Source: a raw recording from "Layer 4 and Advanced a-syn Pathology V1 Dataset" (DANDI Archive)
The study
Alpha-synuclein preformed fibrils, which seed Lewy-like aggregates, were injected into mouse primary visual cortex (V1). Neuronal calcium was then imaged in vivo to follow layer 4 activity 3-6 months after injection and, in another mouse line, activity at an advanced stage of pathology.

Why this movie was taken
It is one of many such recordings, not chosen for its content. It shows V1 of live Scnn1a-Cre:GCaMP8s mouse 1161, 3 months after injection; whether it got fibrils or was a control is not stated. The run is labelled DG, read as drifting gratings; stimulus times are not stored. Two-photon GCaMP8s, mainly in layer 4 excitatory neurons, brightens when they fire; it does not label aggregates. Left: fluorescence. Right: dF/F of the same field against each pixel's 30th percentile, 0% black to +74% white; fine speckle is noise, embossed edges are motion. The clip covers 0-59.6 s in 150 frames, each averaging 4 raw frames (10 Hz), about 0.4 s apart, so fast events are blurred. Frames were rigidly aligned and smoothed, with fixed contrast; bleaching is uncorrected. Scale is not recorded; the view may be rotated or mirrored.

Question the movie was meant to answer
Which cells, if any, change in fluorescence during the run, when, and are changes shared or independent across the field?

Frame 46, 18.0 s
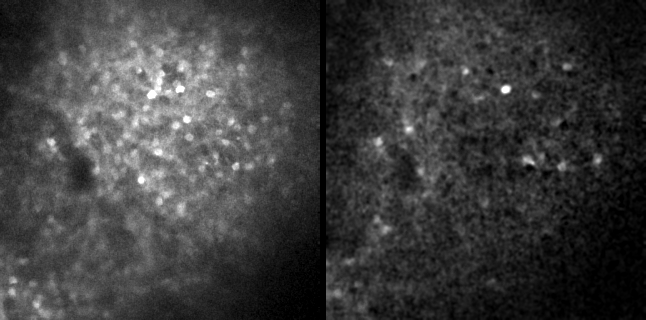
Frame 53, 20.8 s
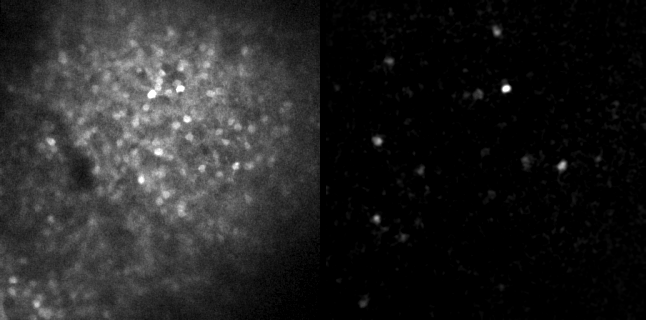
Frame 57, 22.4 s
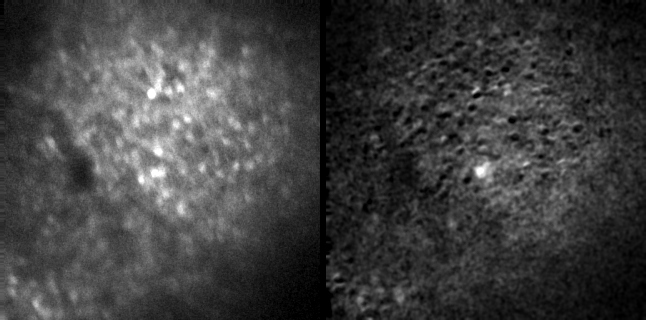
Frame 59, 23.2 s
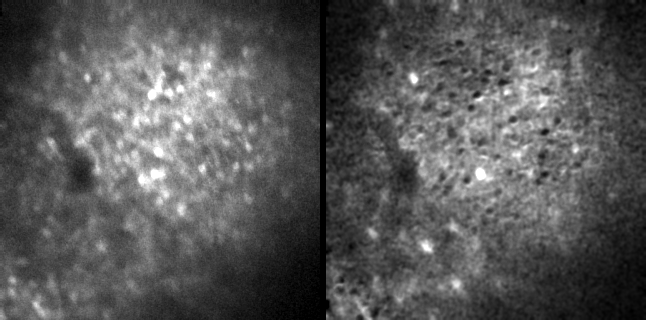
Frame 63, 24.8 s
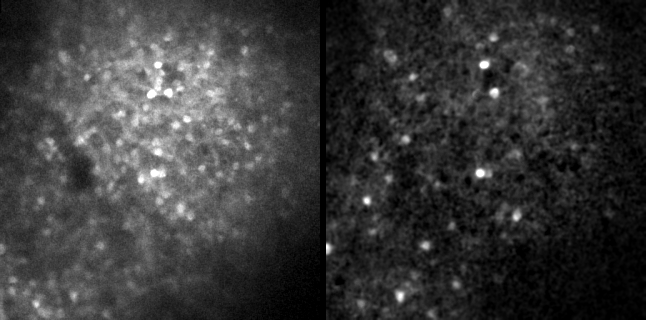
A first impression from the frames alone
The same distant neurons recur together three times in changing combinations. Seen: all three somata are elevated at 18.0 s, with the neighbour weak, and again at 54.4-59.6 s. At 39.6 s the outer row cell and the neighbour are bright together while the lead soma is inconspicuous. These cells are separated by many soma widths, and most neurons between them stay dark. Established: V1 neurons with similar tuning or shared inputs can co-fire, although neighbours are mixed in preference. Inference: this may be a recurring ensemble or a co-tuned set with a variable member, rather than three independent cells. With only three episodes, chance overlap of long events is a serious alternative.

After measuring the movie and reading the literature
Three distant visual-cortex neurons often brighten together
Three well-separated neurons in a mouse's visual cortex brighten together more often than chance would give, but 165 other far-apart trios in the same one-minute clip match or beat them, so this is probably ordinary shared activity, with its cause untested.

The tests this claim most needs cannot be run: grating identity, the full 10 Hz recording, and the same cells in a spontaneous run. What follows is about co-activity in one 60 s clip; its cause is inferred.

The reader's description holds. The lead cell, its neighbour and the outer cell of the distant row rise together near 18 s with the neighbour weak. The neighbour and outer cell rise at 39.6 s while the lead stays low. All three rise from about 54.4 s to the end.

This is not a chance overlap. All three are on in 15 of 150 frames against 4 expected, and none of 16,256 circular shifts reaches their mean correlation. They were already correlated in the first 44 frames, which played no part in choosing them. Focus, motion and background do not explain it. Averaging four raw frames blurs timing, but the shifts keep that blur.

The trio is strong but has company. After nuisance regression, 165 of 195,858 other distant trios match or beat it. That places it in the top 0.1%, and in held-out frames it beats 91% of 300 equally strong trios, which speaks for some stable coupling. Against a closed group, the lead and outer cells have long solo events, onset coincidence is weak for two of three pairs, and the three merge into a 12-cell cluster. Removing five components shared with the other 106 cells cuts two of the three correlations by half or more and the third to 0.08; after 20, only the neighbour-outer pair remains. Comparable trios keep as much. 5 of 5 other movies also show an excess of correlated distant trios, small in one.

Part of the shared drive is probably visual. A 4.0 s rhythm is clear in three grating runs, weak in this one and another, and absent in the one spontaneous run. That it is the grating cycle is inferred. It cannot be the whole story: the trio's onsets are not individually locked to it, coupling survives removal of each cycle's mean, and the rest of the population is not clearly alike in the three episodes. Nor is it one global signal, since the largest shared component explains 4% or less of each cell.

The record says nothing on this and no paper from it was found. The nearest known result is recurring V1 ensembles beyond shuffles (PMC8376248). What is left as new is only that such co-activity is seen in this layer 4 clip. Treatment is unknown, so nothing here bears on fibrils.

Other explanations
1) A discrete recurring ensemble with a variable member. About 12%. For: A, B and C form a cluster of their own at linkage distance 0.6; the held-out coupling beats 91% of equally strong trios. Against: the cluster grows to 12 cells at 0.7; each has different top partners; 1 of the 15 ROIs listed (C) is strongly on in all three episodes; after 20 shared components AB is 0.04 and AC 0.10, only BC staying at 0.42. The evidence is better for a B-C pair than for a trio.
2) Solely co-tuned to one repeated grating. Under 5%. Needs stimulus identities; cannot be run. Indirect evidence is against: similarity of the rest of the population between episode cycles is 0.02, -0.05 and 0.18 (70th-85th percentile), and episode starts differ in phase.
3) Chance overlap of long events. About 2%. Against: shift tests and held-out frames. Selection by eye limits the exact p.
4) Motion or focus. About 1%. Residual shift at most 0.55 px; image-match correlations -0.12 to -0.20; worst frames about 57-63. Axial position was only proxied.
5) Neuropil. About 1%. Slopes 0.6-1.2 leave AC 0.38-0.43 and BC 0.69, though B's uncorrected trace follows the field mean.
6) A fibril effect: untestable, treatment is not recorded.

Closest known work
Nearest: PMC8376248 (opened by passages): neuronal ensembles in mouse visual cortex, spontaneous and grating-evoked, exceed shuffled activity and can last weeks. Same: repeated co-activity of a set of V1 neurons beyond shuffles. Differs: layer 2/3, known stimuli, long sessions. Left as new: only that such co-activity is also visible in one 60 s clip of a layer 4 recording from this fibril dataset.
PMC4338011 (opened by passages): pair correlations in mouse V1 fall weakly with distance and are higher for similar preferred direction; mean spontaneous r 0.02-0.03, so this trio is far above a typical pair.
PMC4040453 (opened by passages): noise correlation falls with distance, signal correlation does not.
PMC7092962 (opened by passages): around 90% of layer 4 neurons respond to gratings, with broader tuning than superficial layer 2/3. Tuning, not co-activity.
PMC8643497 (opened by passages): striatal fibril seeding raises whisking-associated correlations in somatosensory layer 2/3; no difference in stationary epochs. Different area, layer and time; group comparison.
PMC11015011 (abstract only): V1 ensembles with activated and inactivated members.

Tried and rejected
- Chance, motion/focus and neuropil as full explanations: rejected.
- A unique trio: not supported.
- One global state signal: not supported; the largest shared component explains at most 4% of each cell.
- Same grating in the episode cycles: no support.
- Fixed repeating stimulus order: no common lag.
- Rise-signal periodogram: the 10-frame period passes threshold in one movie only (other2); in the main movie it is below, so the field-mean fold was used.
- Same cells in other movies of the mouse: different fields.
- A script stopped with an indexing error; the rest was rerun.
- Processing: averaging 4 raw frames blurs timing to 0.4 s and lengthens events, but circular shifts keep that blur. Rigid alignment and 0.5 px smoothing cannot join cells 31-94 px apart. Traces come from the fluorescence panel, so the dF/F baseline cannot create the correlation. The 60 s excerpt of a 150 s run is the main limit: few independent events, and stimulus repeats may lie outside it. Display inversion clips about 0.1% of left-panel pixels.

